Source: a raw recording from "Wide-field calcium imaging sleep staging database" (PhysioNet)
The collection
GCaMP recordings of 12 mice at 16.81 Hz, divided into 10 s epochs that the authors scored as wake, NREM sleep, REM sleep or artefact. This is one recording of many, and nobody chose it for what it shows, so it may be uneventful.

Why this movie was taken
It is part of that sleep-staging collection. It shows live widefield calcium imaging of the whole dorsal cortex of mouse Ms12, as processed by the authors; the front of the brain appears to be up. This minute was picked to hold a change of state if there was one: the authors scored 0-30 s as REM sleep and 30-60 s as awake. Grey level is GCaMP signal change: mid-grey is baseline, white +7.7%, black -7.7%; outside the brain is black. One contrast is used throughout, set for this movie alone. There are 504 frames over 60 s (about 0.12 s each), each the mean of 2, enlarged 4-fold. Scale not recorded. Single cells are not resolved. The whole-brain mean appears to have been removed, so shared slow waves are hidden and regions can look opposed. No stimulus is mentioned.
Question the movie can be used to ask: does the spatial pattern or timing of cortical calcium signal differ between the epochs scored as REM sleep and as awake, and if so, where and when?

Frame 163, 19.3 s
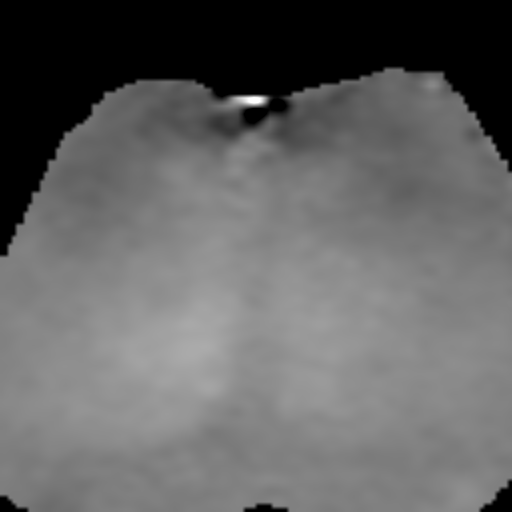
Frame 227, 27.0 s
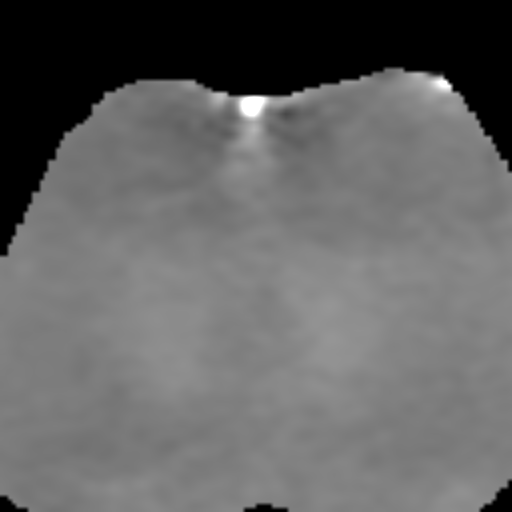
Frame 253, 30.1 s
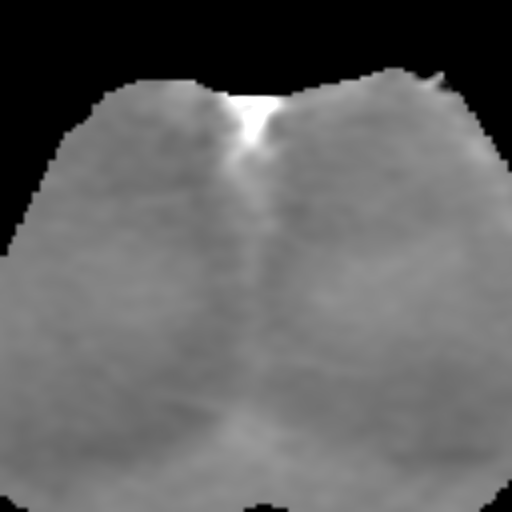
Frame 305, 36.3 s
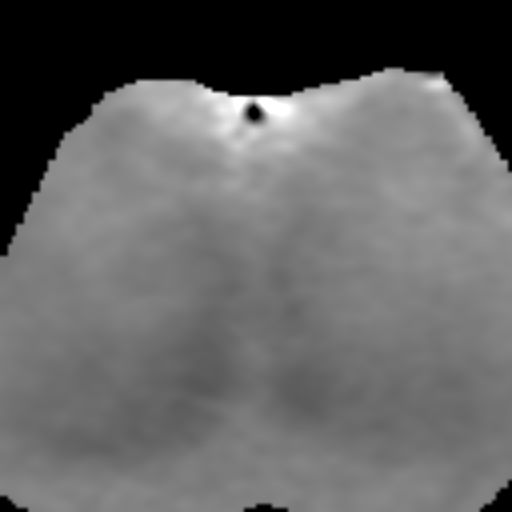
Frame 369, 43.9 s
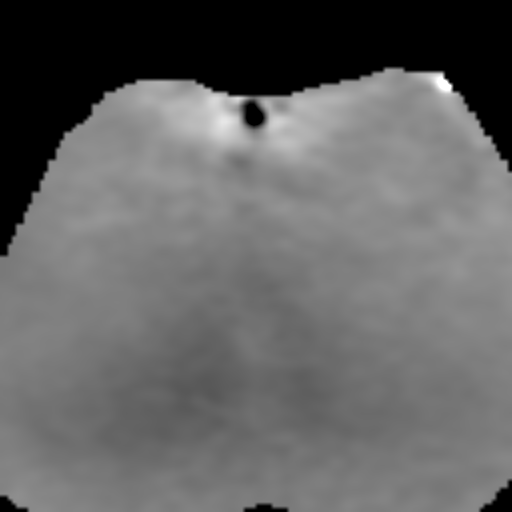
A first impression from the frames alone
The REM pattern collapses before the scored switch, and the frontal rise follows several seconds later. Seen: posterior activation drops from about 26.5 s and again from about 29.2 s. Frontal and anterolateral cortex becomes clearly high only after about 34 s, leaving an intermediate pattern with central islands and a low posterior cortex. With the mean removed, a pure seesaw would bring both changes together, so the lag suggests at least two processes. Known: epochs are scored in 10 s blocks, so the early start may be only a label limit. Inference: REM drive is withdrawn first and waking sensorimotor recruitment follows, perhaps when the animal starts to move.

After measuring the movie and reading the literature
Only a small frontal patch clearly lags waking
In two awakenings from REM sleep in one mouse, most of the front of the cortex brightened in steps alongside the dimming at the back, while only a patch beside the front midline was clearly late, and part of the apparent delay follows a brief brightening of structures that look like large blood vessels.

No movement, EEG/EMG, reflectance or unremoved mean is available, so cause is untested. The sample is two REM-to-wake transitions in one mouse.

As the mouse leaves REM sleep, its cortex swaps a pattern with posterior cortex high and frontal cortex low for the reverse. That axis is known: PMC9653484 reports motor cortex suppressed and visual and retrosplenial cortex raised in REM, with global signal removal. What would be new is the order of regions at awakening.

The first reader correctly saw the posterior fall begin before 30 s and the intermediate map at 27-34 s. The early start needs no biology: labels cover 10 s, and in 1 of 1 other transition, fc8, the main change comes at 35-37 s, after its label.

The general frontal delay is mostly not there. In fc9, half-changes are 29.3 s posterior, 29.8 s anterior edge and 30.0 s lateral frontal; best lags in both movies are at most 0.24 s. The anterior edge rose in 5 of 6 posterior steps, lateral frontal cortex in 4 of 6; fc8 has one posterior step without either. A dip at 31-34 s then delays completion. Only a medial frontal patch, putative M2, is clearly late, in 2 of 2 transitions.

During the pause an anterior midline wedge, a posterior confluence and vessel-like lines brighten, with the same map in both awakenings, r 0.94, and weaker or reversed elsewhere. Waking from REM reverses a large blood-volume rise within seconds, pial arteries constrict, and such changes alter fluorescence unevenly. That these structures are sinuses is inference.

I tested specificity by subtracting regional signals with slopes learnt in other movies. Three of 4 vessel-region corrections remove the lateral completion delay in both transitions; 0 of 6 non-vessel corrections does. One vessel correction failed, one also slowed the posterior curve, and a within-movie regression was unstable. Putative M2's half-change stayed later than posterior in 20 of 20 tests, but its 80% time did not always, and it shows long lags in other windows too.

Processing could have produced part of this. Mean removal forces the whole map to balance at each instant, so vessel brightening must push other areas down; it does not force two chosen regions to move together. Hence the reader's inference from lag to two neural processes does not follow. Two-frame averaging is too short to make second-long lags. Choosing a minute centred on a label limits plateau estimates, and fc8 lateral half-times shift with them.

Verdict: a stepwise, largely simultaneous front-back switch, plus a possible late medial frontal step that needs haemodynamic channels and more mice.

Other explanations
1. REM drive withdrawn first, then waking sensorimotor recruitment with movement. FOR: putative M2 lags in 2 of 2 transitions and survives vessel correction. AGAINST: anterior edge rises in 5 of 6 posterior steps, lateral in 4 of 6; no movement data. Likelihood about 0.25 for the medial patch, about 0.1 for all frontal cortex.
2. Pure mean-removal seesaw. FOR: flat mean, PC1 90%. AGAINST: central and medial regions follow other courses. The constraint balances the whole map at each instant, not two chosen regions, so a lag between two regions does not by itself show two neural processes. About 0.1 alone.
3. 10 s label granularity for the early start. FOR: main change early in fc9, about 5 s late in fc8. AGAINST: no EEG to check. About 0.9 for that part.
4. Brain motion. FOR: frontal-edge flicker; raw frames unavailable. AGAINST: slow, symmetrical, vessel-shaped change. About 0.1.
5. Stepwise awakening (partial arousal, wake, then movement). FOR: discrete steps in 2 of 2. AGAINST: no EEG/EMG. About 0.3; compatible with the best explanation.

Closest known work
Nearest: PMC9653484 (passages opened). Same: widefield calcium imaging with global signal removal; motor cortex higher in wake and suppressed in REM, visual and retrosplenial the opposite. Left as new: order of regions at REM-to-wake, not reported in the passages read.
PMC7758068 (passages opened). Same: REM-to-awake has the largest haemoglobin change, reversing within seconds. Differs: no mean-removed calcium map.
PMC9941497 (passages opened). Same: pial arteries constrict on waking from REM. Differs: two-photon vessel imaging.
PMC12119086 (passages opened). Same: haemodynamic occlusion changes fluorescence by about 1%, unevenly over cortex. Differs: awake mice.
PMC12459234 (passages opened). Human EEG at awakening peaks front first, occipital last; a different signal and the opposite order.

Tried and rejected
AGAINST MY READING: fc7 wedge correction left lateral 80% at 35.7 and 42.7 s. fc7 confluence correction leaves a posterior 80% of 33.9 s in fc9, so part of the agreement comes from moving either curve. Within-movie vessel regression was unstable, coefficients -1.34 to +1.37, and shifted posterior and lateral 80% to 38 s or later. The confluence tracks posterior cortex positively at the switch (r 0.9) but not in most other windows, so it is not a constant leak. fc8 lateral half-times range from 28.0 to 36.8 s with plateau choice. fc8 has one posterior step without a frontal rise.
AGAINST THE LATE-PATCH READING: putative M2 also shows long or search-limit lags outside transitions (whole-movie right-side optima at 10 s), and 80% times are not always later than posterior (fc8, e.g. left 41.5 vs 42.3 s). With two slow transitions no significance can be given. The patch lies beside the wedge, so scattered light may reach it.
REJECTED: saturation and repeated frames. Ms7 movies as replicates (no REM-to-wake). Awakening-only midline brightening: fc4, all awake, has a midline/confluence event near 20 s.
ROIs came from fc9's own change map, so only fc8 is a partly independent test.

